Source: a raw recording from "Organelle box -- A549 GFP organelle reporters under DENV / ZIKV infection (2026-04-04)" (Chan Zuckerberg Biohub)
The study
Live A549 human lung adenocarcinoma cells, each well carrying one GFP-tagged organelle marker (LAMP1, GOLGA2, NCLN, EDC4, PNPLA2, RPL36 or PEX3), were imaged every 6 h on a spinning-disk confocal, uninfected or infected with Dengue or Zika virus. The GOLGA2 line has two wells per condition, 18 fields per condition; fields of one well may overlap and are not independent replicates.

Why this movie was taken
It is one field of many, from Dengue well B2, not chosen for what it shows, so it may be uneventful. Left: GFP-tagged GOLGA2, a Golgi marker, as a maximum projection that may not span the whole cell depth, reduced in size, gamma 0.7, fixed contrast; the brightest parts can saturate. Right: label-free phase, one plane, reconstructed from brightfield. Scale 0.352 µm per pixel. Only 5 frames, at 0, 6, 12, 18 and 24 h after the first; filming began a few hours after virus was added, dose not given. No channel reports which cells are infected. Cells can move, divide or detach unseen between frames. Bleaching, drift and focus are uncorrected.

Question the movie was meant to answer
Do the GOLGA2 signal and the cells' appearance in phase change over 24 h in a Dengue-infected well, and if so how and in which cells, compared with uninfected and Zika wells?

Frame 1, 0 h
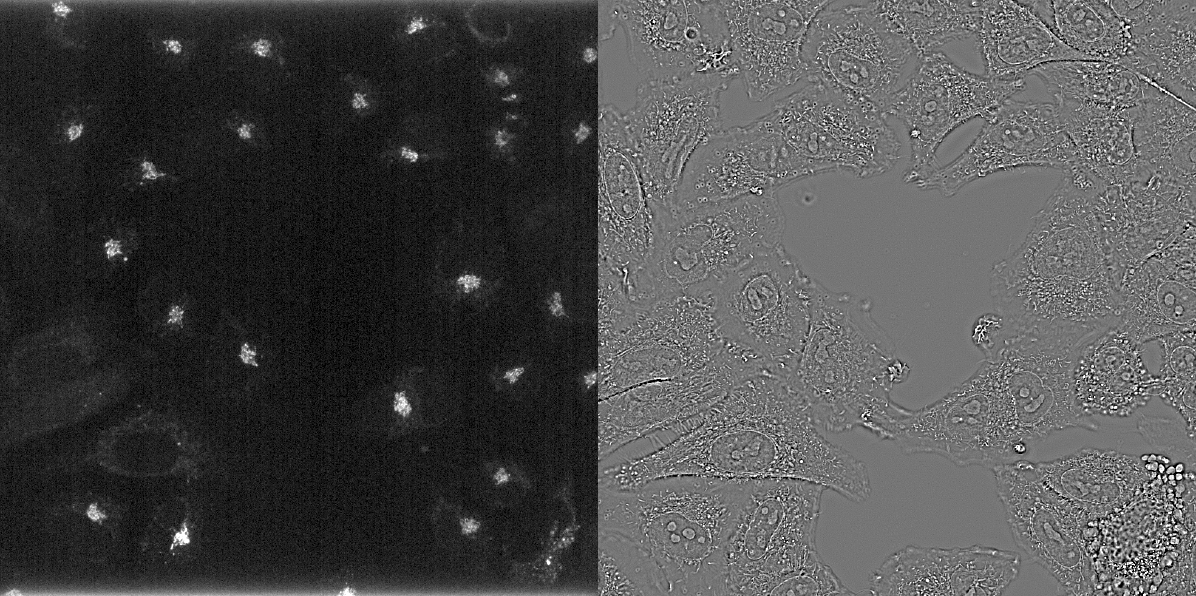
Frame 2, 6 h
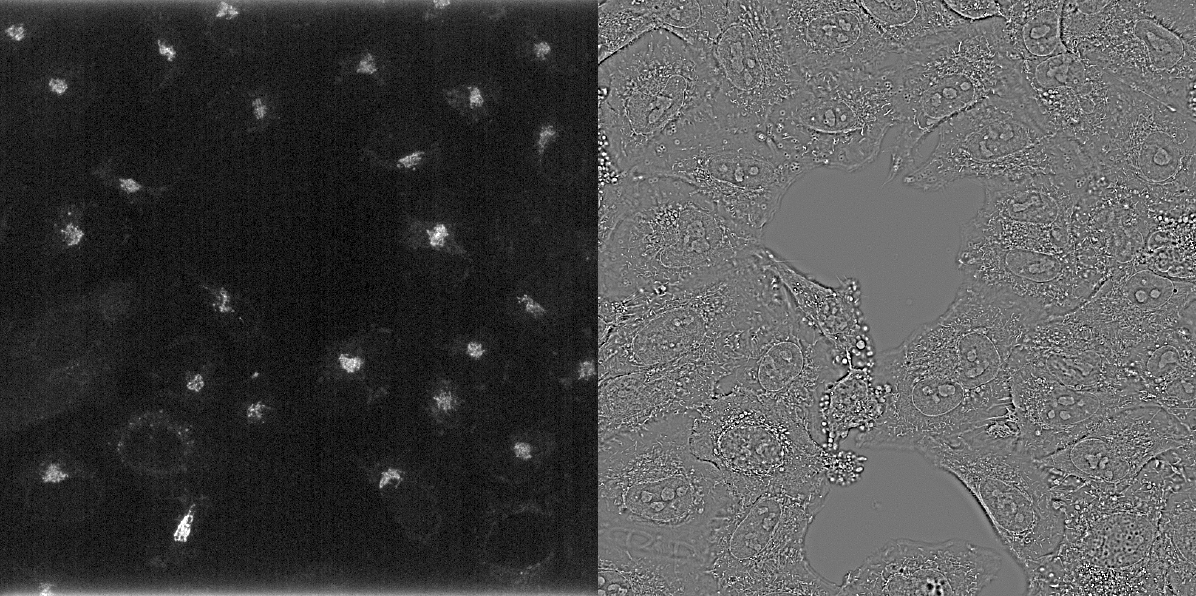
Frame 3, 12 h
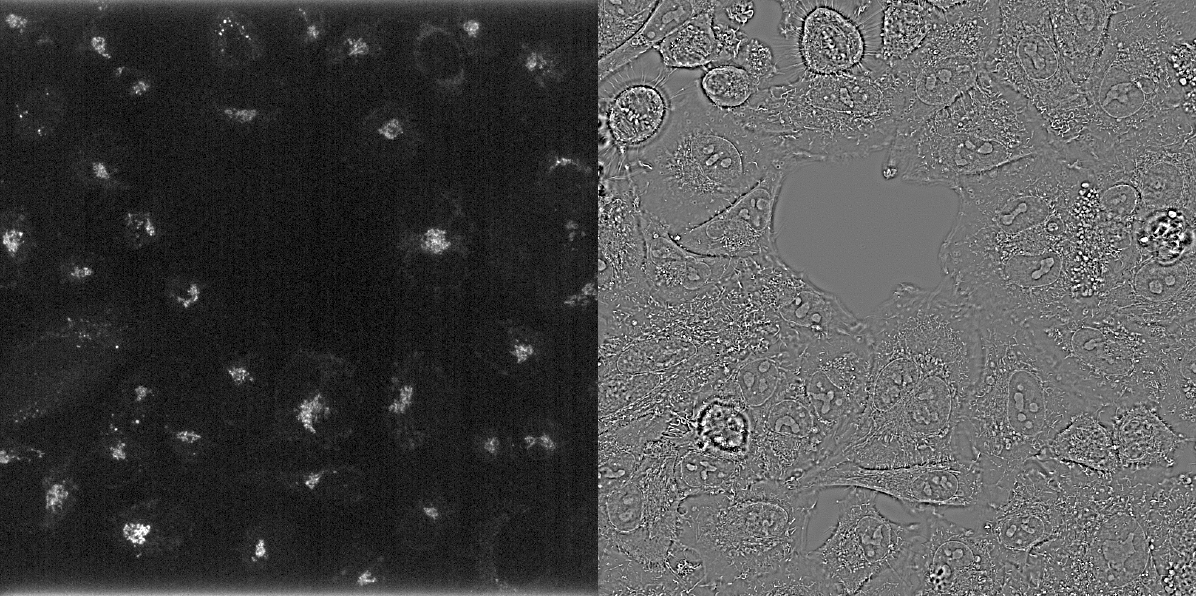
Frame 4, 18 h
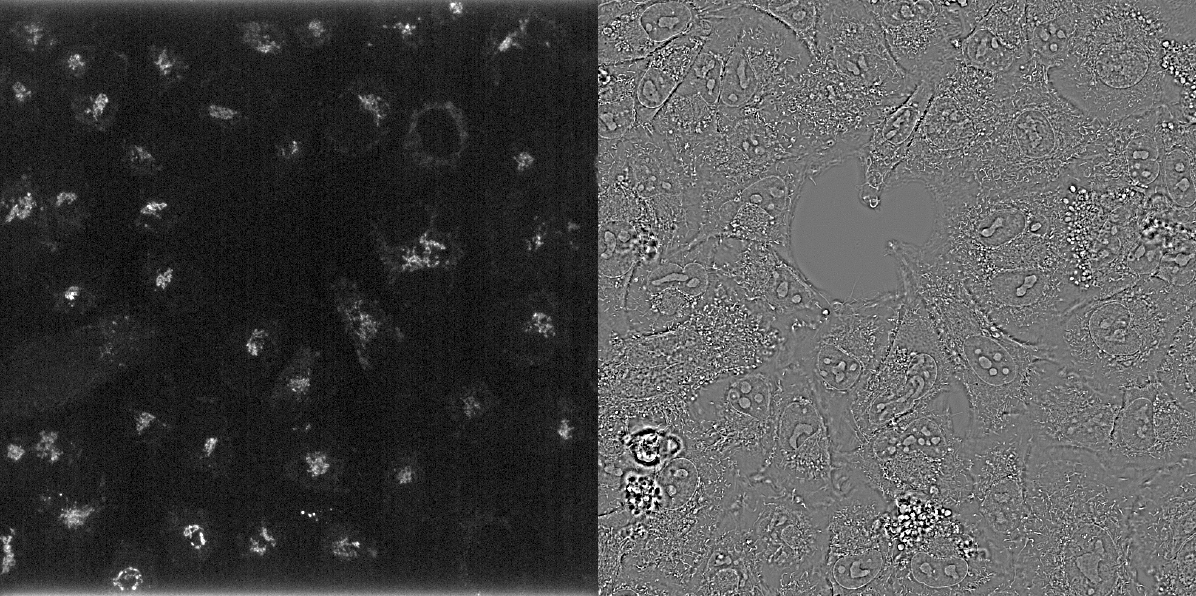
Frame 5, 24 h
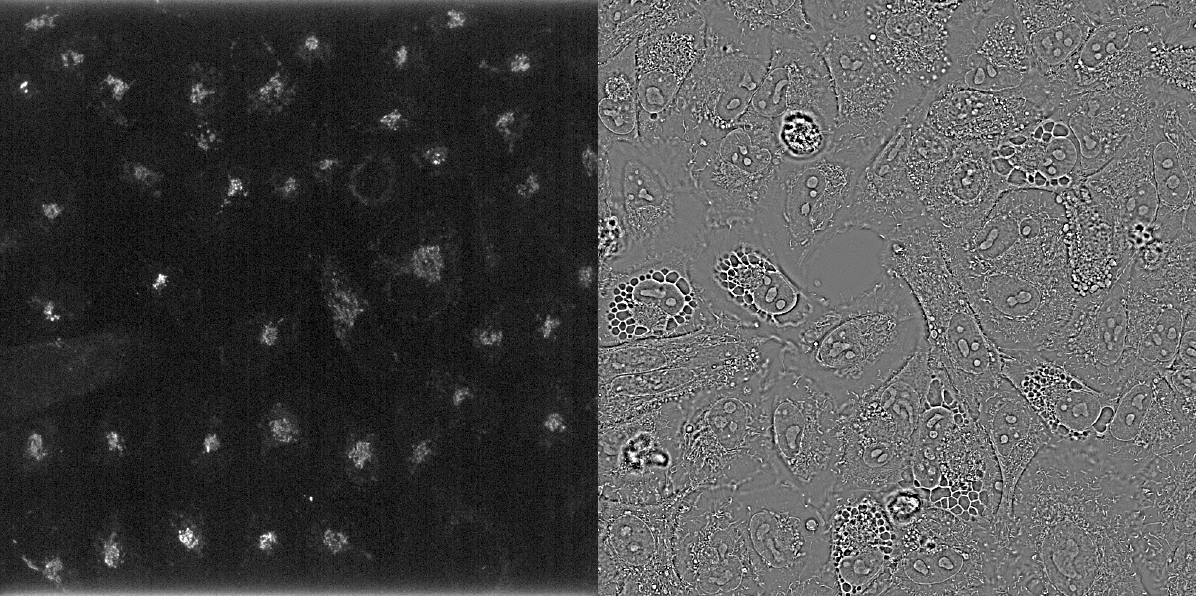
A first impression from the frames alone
Scattered cells become packed with honeycomb vacuoles within one 6 h interval. Seen: at 24 h six cells are filled with large, clear, mutually flattened vacuoles, while nuclei and nucleoli remain visible and neighbours look normal. None looked like this at 18 h. Per the earlier notes, another field of this Dengue well shows the same, and the uninfected fields viewed do not. Inference: a threshold-like late response in a subset of cells, possibly the infected ones. Swollen ER, endolysosomes or macropinosomes are all possible. A well-specific medium or osmotic effect is not excluded, because the second Dengue well shows it weakly at most.

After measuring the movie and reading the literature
Some Dengue-exposed cells fill with watery vacuoles
After 24 hours of filming, 14 cells in three of four fields from two Dengue-exposed wells were packed with clear, watery-looking bubbles that were not seen six hours earlier, but too few uninfected cells were examined to prove that the virus is the cause.

First, what could not be shown. No channel marks infected cells, no ER or endolysosome marker was available, and the control is thin: 14 of 182 objects in four Dengue fields against 0 of 27 in one uninfected field, p = 0.22, or 8 of 135, p = 0.35, without the discovery movie. The cause is therefore inferred.

What is seen is clear. By 24 h six cells in this field are packed with mutually flattened vacuoles, dark in phase and so probably watery, while nuclei, nucleoli and most neighbours look normal. No such cell is seen at 18 h. Some of the six cannot be traced to a particular cell at 18 h, so the rapid onset applies to the field.

The finding repeats: 4 of 53 objects in another field of the same well and 4 of 37 in a field of the second Dengue well, two of them partial. A fourth Dengue field has 0 of 45, with one cell carrying two large vacuoles. Presence in two wells argues against a fault in one well. The Zika field has 0 of 41 honeycomb cells, though it shows clear perinuclear spaces and blebbing cells. Automatic counts agree in direction (16 to 63, 9 to 37, 8 to 29 between 18 and 24 h; uninfected 2 to 2) but do not rise in the fourth Dengue field (10 to 10), and rise in Zika (9 to 34) without honeycomb, partly from dead cells.

GOLGA2 lies beside the nucleus in most vacuolated cells, but is scattered in one and in two patches in another. It is not enriched over lumens, which disfavours swollen GOLGA2-coated Golgi; a maximum projection cannot show exclusion. It is brighter than the field median in 13 of 14 cells, near 1 in two, a post hoc result that thicker cells could explain.

The best explanation remains a late effect of Dengue on a subset of cells, about 0.6. Swollen ER leads because Zika is reported to do this; macropinosomes or endolysosomes fit nearly as well. Background vacuolation is a live rival. A threshold-like response is not established, since partial cells exist and sampling is 6 h.

There is no source paper. The nearest papers I opened describe Zika vacuolation in myoblasts and Dengue-exposed blood monocytes; I found none for Dengue in A549 cells, but the main Zika paper could not be opened. If confirmed, this is a new case of a known kind. Counting the remaining uninfected fields, then NCLN and LAMP1 lines with antigen staining, would decide it.

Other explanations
1. Compartment rival, also infection-linked: macropinosomes or swollen endolysosomes, about 0.35. Looks the same in phase; A549 cells undergo drug-induced methuosis (search opening). Only GOLGA2 was available, so not tested.
Cause rivals, which with infection (0.6) share the total:
2. Ordinary background vacuolation of A549 cells, such as late culture stress: about 0.17. For: 0/27 uninfected does not exclude it, and the uninfected field is sparser. Against: none in 41 Zika-field objects.
3. Well, medium or osmotic effect: about 0.1. Against: seen in two separate Dengue wells, and most neighbours are spared.
4. Something in the inoculum, or an indirect cytokine effect: about 0.1. TNF drives vacuolation in Dengue-exposed blood monocytes. No mock-inoculum control is described.
5. Focus, reconstruction or display artefact: about 0.03. Nucleoli are sharp at 18 and 24 h and same-plane neighbours look normal. Lipid droplets: disfavoured, since lumens are dark whereas droplets are expected to be bright (established knowledge).

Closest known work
Nearest opened: PMC7508361 (passages): Zika in human myoblasts, caspase-independent, paraptosis-like vacuolation, with electron microscopy at 48 h. Same: massive vacuolation in a flavivirus infection. Differs: virus and cell.
PMC8121593 (passages): Dengue exposure vacuolates blood monocytes at 24 h (82.5% vs 24.1% mock), tied to TNF. Same virus; differs in phagocytes and stained smears.
PMC9555206 (passages): Zika in neural progenitors, 88% of virion-positive cells with vacuoles; differs in virus, cell and electron microscopy readout.
PMC6971992 (review passages): ER-derived vacuolation by Zika; the passages read do not report it for Dengue.
PMC10754076 (passages): Zika and Dengue gather ER in a perinuclear replication zone; the passages read do not mention such vacuoles.
PMC5470047 (Zika massive vacuolization, EMBO J 2017): tried, not in the open collection; whether it tested Dengue or A549 is unknown.
PMC1082913 (search opening only): Dengue 2 in monocytes, huge vacuoles at 1-6 h.
PMC9267113 (search opening only): drug-induced methuosis in A549; no virus.
Left as new, if infection is the cause: honeycomb vacuolation in live Dengue-exposed A549 cells, bounded to 18-24 h of filming.

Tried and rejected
Focus or reconstruction artefact: disfavoured. Restriction to one well, one of the first reader's refuters: rejected by DENV2_6. Equal frequency in uninfected wells, another refuter: NOT excluded (0/27, p = 0.22). Viral antigen: not testable.
Withdrawn on re-check: that the Golgi is always one intact patch (2 of 14 exceptions), that lumens exclude GOLGA2 (the projection cannot show exclusion), and that each vacuolated cell was followed from 18 h.
A first detector counted dead cells and Zika debris; the second is better but still does.
Projection and excerpting: vacuoles are in single-plane phase, so projection cannot create them, but the single plane could hide vacuoles above or below it at earlier times. The GOLGA2 maximum projection could hide exclusion and could make thicker cells look brighter. Gamma, display scaling and saturation affect the brightness ratios. The 6 h sampling makes the onset look sudden. The movies opened are an excerpt of the 54 fields.
A folder other5 that I had not opened lay in the sandbox; its identity is undocumented and using it would exceed the five-movie limit, so I did not read its images.

